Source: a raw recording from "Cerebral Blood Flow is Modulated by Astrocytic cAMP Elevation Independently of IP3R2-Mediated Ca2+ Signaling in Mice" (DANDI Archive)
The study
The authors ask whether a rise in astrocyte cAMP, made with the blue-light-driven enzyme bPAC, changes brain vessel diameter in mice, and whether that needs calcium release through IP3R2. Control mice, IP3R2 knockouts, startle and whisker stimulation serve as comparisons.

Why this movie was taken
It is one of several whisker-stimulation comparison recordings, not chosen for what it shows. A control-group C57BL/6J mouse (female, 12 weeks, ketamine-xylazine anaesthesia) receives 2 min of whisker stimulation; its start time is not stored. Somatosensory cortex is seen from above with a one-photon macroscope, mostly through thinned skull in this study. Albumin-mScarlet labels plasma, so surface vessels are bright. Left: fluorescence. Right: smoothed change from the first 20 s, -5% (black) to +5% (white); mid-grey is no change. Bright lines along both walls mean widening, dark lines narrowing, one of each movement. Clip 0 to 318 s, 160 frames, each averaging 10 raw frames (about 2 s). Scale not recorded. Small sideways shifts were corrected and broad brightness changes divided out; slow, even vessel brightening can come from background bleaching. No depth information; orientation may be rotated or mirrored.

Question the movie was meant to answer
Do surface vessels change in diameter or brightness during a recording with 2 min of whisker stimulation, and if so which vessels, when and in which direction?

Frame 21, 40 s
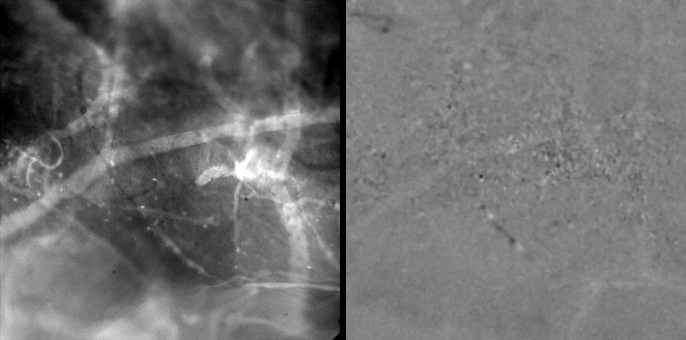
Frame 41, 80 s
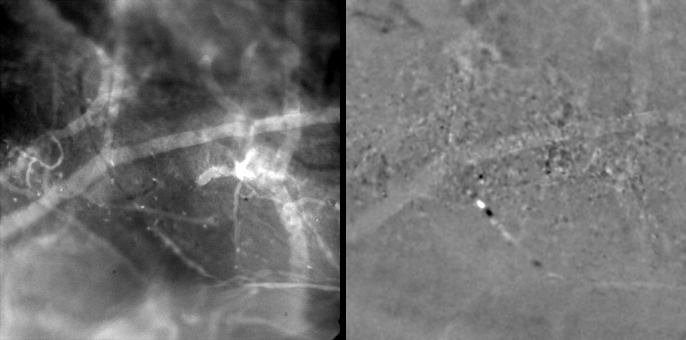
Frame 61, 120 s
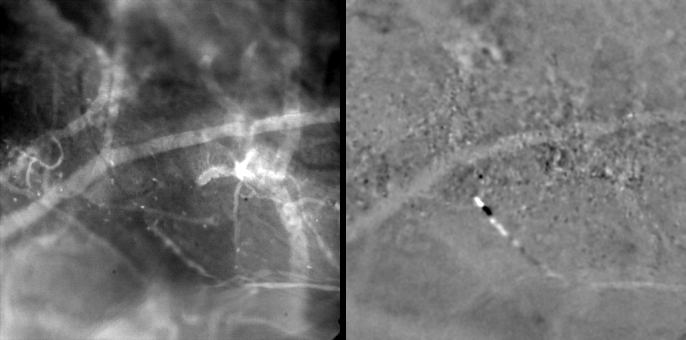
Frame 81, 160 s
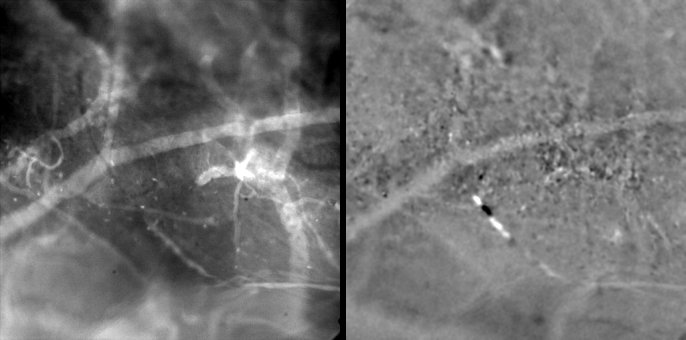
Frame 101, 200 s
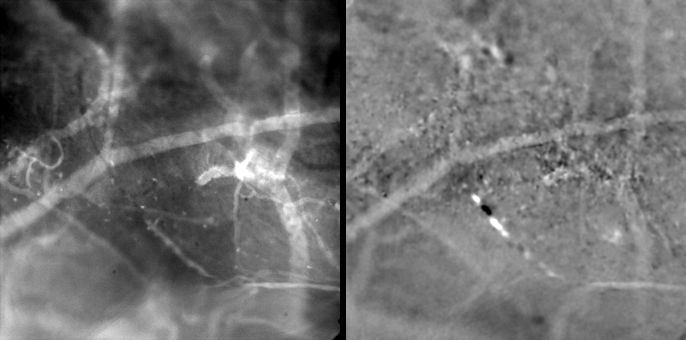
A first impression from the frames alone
A crowded small vessel carries packed red cells and plasma at near standstill, reverses, and becomes richer in plasma. Seen: alternating plasma-rich and plasma-poor segments shift together along one line. They move away from the trunk until about 36 s and then toward it. Plasma signal strengthens over much of the vessel from 86 s, and the dark segment shrinks to a spot by 318 s. No other vessel in the field shows this clearly. The far end appears to run toward the thin distant branch. Established: in other work, single cortical capillaries stall or fluctuate, and red cells and plasma split unequally at branches. Inference: this may be a low-pressure bridge or partly blocked vessel that receives mostly plasma from the distant branch. A meningeal vessel disturbed by skull thinning is also possible.

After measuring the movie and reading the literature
Blood column creeps through one nearly stalled microvessel
In one small vessel over an anaesthetised mouse's cortex, a clear plug of plasma stayed almost still for about 40 s and then crept jerkily in one direction for over four minutes, later followed at a fixed distance by a second stretch of plasma, while the tissue beside it stayed in place.

What could not be tested comes first. There is no depth, red-cell, platelet or leukocyte label, no stimulus time, no second session of this vessel, and only 2 s averages. Cause and cell content are therefore inference, and the claim covers 1 vessel in 1 mouse, seen in 1 of 6 recordings.

In that vessel a bright plasma plug about 11 px long stays nearly still for some 40 s with small to-and-fro steps, then creeps about 24 px toward the trunk, crossing a junction on the way. From about 200 s a second plasma front follows. From 216 s, when both edges can be measured separately, they move 6.6 and 6.9 px, and the dark stretch between them keeps its length at 24.4 px with an SD of 0.36. A column sliding as a unit would do this. Fixed marks, raw side bands and the neighbouring vessel do not move with it. The finer beads lower down move in the same rhythm (r = 0.78; at most 0.29 when shifted in time).

Several measurements went against the first account or mine. Early reversal is only 2 px, and forward steps recur throughout. The shrinking black spot is just where the bright plug lay during the baseline. My first estimate that the lower beads travel 3.3 times as far does not hold: with the same method, vessel-free bands give summed drifts up to 64 px. Flow division at the small Y, which that ratio suggested, is left with only weak support (side-branch brightness against creep speed, r = 0.32). Vessel widths do not follow the creep.

Could the processing have made it? Averaging could hide motion within 2 s but could not create a plug and gap of lasting shape. The difference panel created the black spot, but the motion is in the fluorescence panel. The whole recording is shown, so excerpting is not a concern. Part of the general brightening may be background drift; the strong gain behind the plug is not.

An automatic test passed 1 of 19 bright ridge segments here, part of this vessel and only narrowly, and 0 of 107 in five other movies. It does not count dark vessels and its marks were chosen with this case known, so it is a rough count. One vessel in the same mouse shows a stepwise plasma gain without travelling beads.

The best account is near-stagnant flow. Skull thinning, partial obstruction or a natural low-pressure link remain open. The nearest opened paper (PMC10495839) shows that cortical microvessels stall in ordinary mice; PMC4332216 calls stops rare and brief, without such packing. What remains is an unusually long and clear single example of a known kind. The source paper could not be opened.

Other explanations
1. Fast flow aliased by averaging (3%). Against: the plug keeps its shape and the gap its length (SD 0.36 px) while steps are mostly below 1 px per frame. Raw 5 Hz frames were not available, so to-and-fro motion within 2 s stays possible.
2. Fixed wall beads moved by tissue shift or registration (2%). Against: marks and raw side bands stay within about 0.7 px. Static beads do exist at s 90-140, under a moving pattern.
3. Bleaching, brightness division or the difference display (2% for the motion). The motion is in the fluorescence panel. For: these may add a few grey levels to the general plasma gain (background drifts 2-4), and the black spot is a display effect.
4. Whisker stimulation as trigger of the creep (about 10%). Onset not stored, no repeat; widths correlate with plug velocity at |r| 0.22 or less. Neither supported nor excluded.
5. Leukocyte or clot holding the column (open, no cell label). The plug passes a junction, so nothing fully blocks that point.

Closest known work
Nearest opened: PMC10495839 (passages), Bessel two-photon capillary stalling in mouse cortex. Same: single microvessels stop under ordinary conditions, and the authors note that small red-cell shifts between frames still mean some flow. Differs: capillary stalls, not a creeping two-front column followed for minutes.
PMC4332216 (passages): red-cell stops in adult capillaries were rare and brief and cells did not pack so tightly as to exclude labelled plasma. Differs: stretches here look plasma-poor for minutes, at lower resolution.
PMC6750893 (passages): red-cell effects on velocities at brain capillary bifurcations; no stagnant vessel in passages read.
PMC3459989 (passages): model of open/closed capillary states, not an observation.
PMC12340613 (abstract opening only): stalls cause rapid hypoxia.
Kleinfeld 1998 on stalls and reversals is from memory; PMC28125 not available, a lead only.
Left as new: one long, clear example in wide-field plasma imaging; no new principle.

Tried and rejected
Speed ratio of 3.3 between lower and upper part: withdrawn, because vessel-free bands give summed drifts as large as -64 px with the same method. Flow split at the small Y: weak, r = 0.32. Plug velocity against vessel widths: |r| 0.22 or less; thin vertical vessel's width fit failed. Dominant rhythm: no peak above 5% of power. Shrinking black spot: baseline effect. First automatic scan: not specific. Micrometres: no scale recorded.

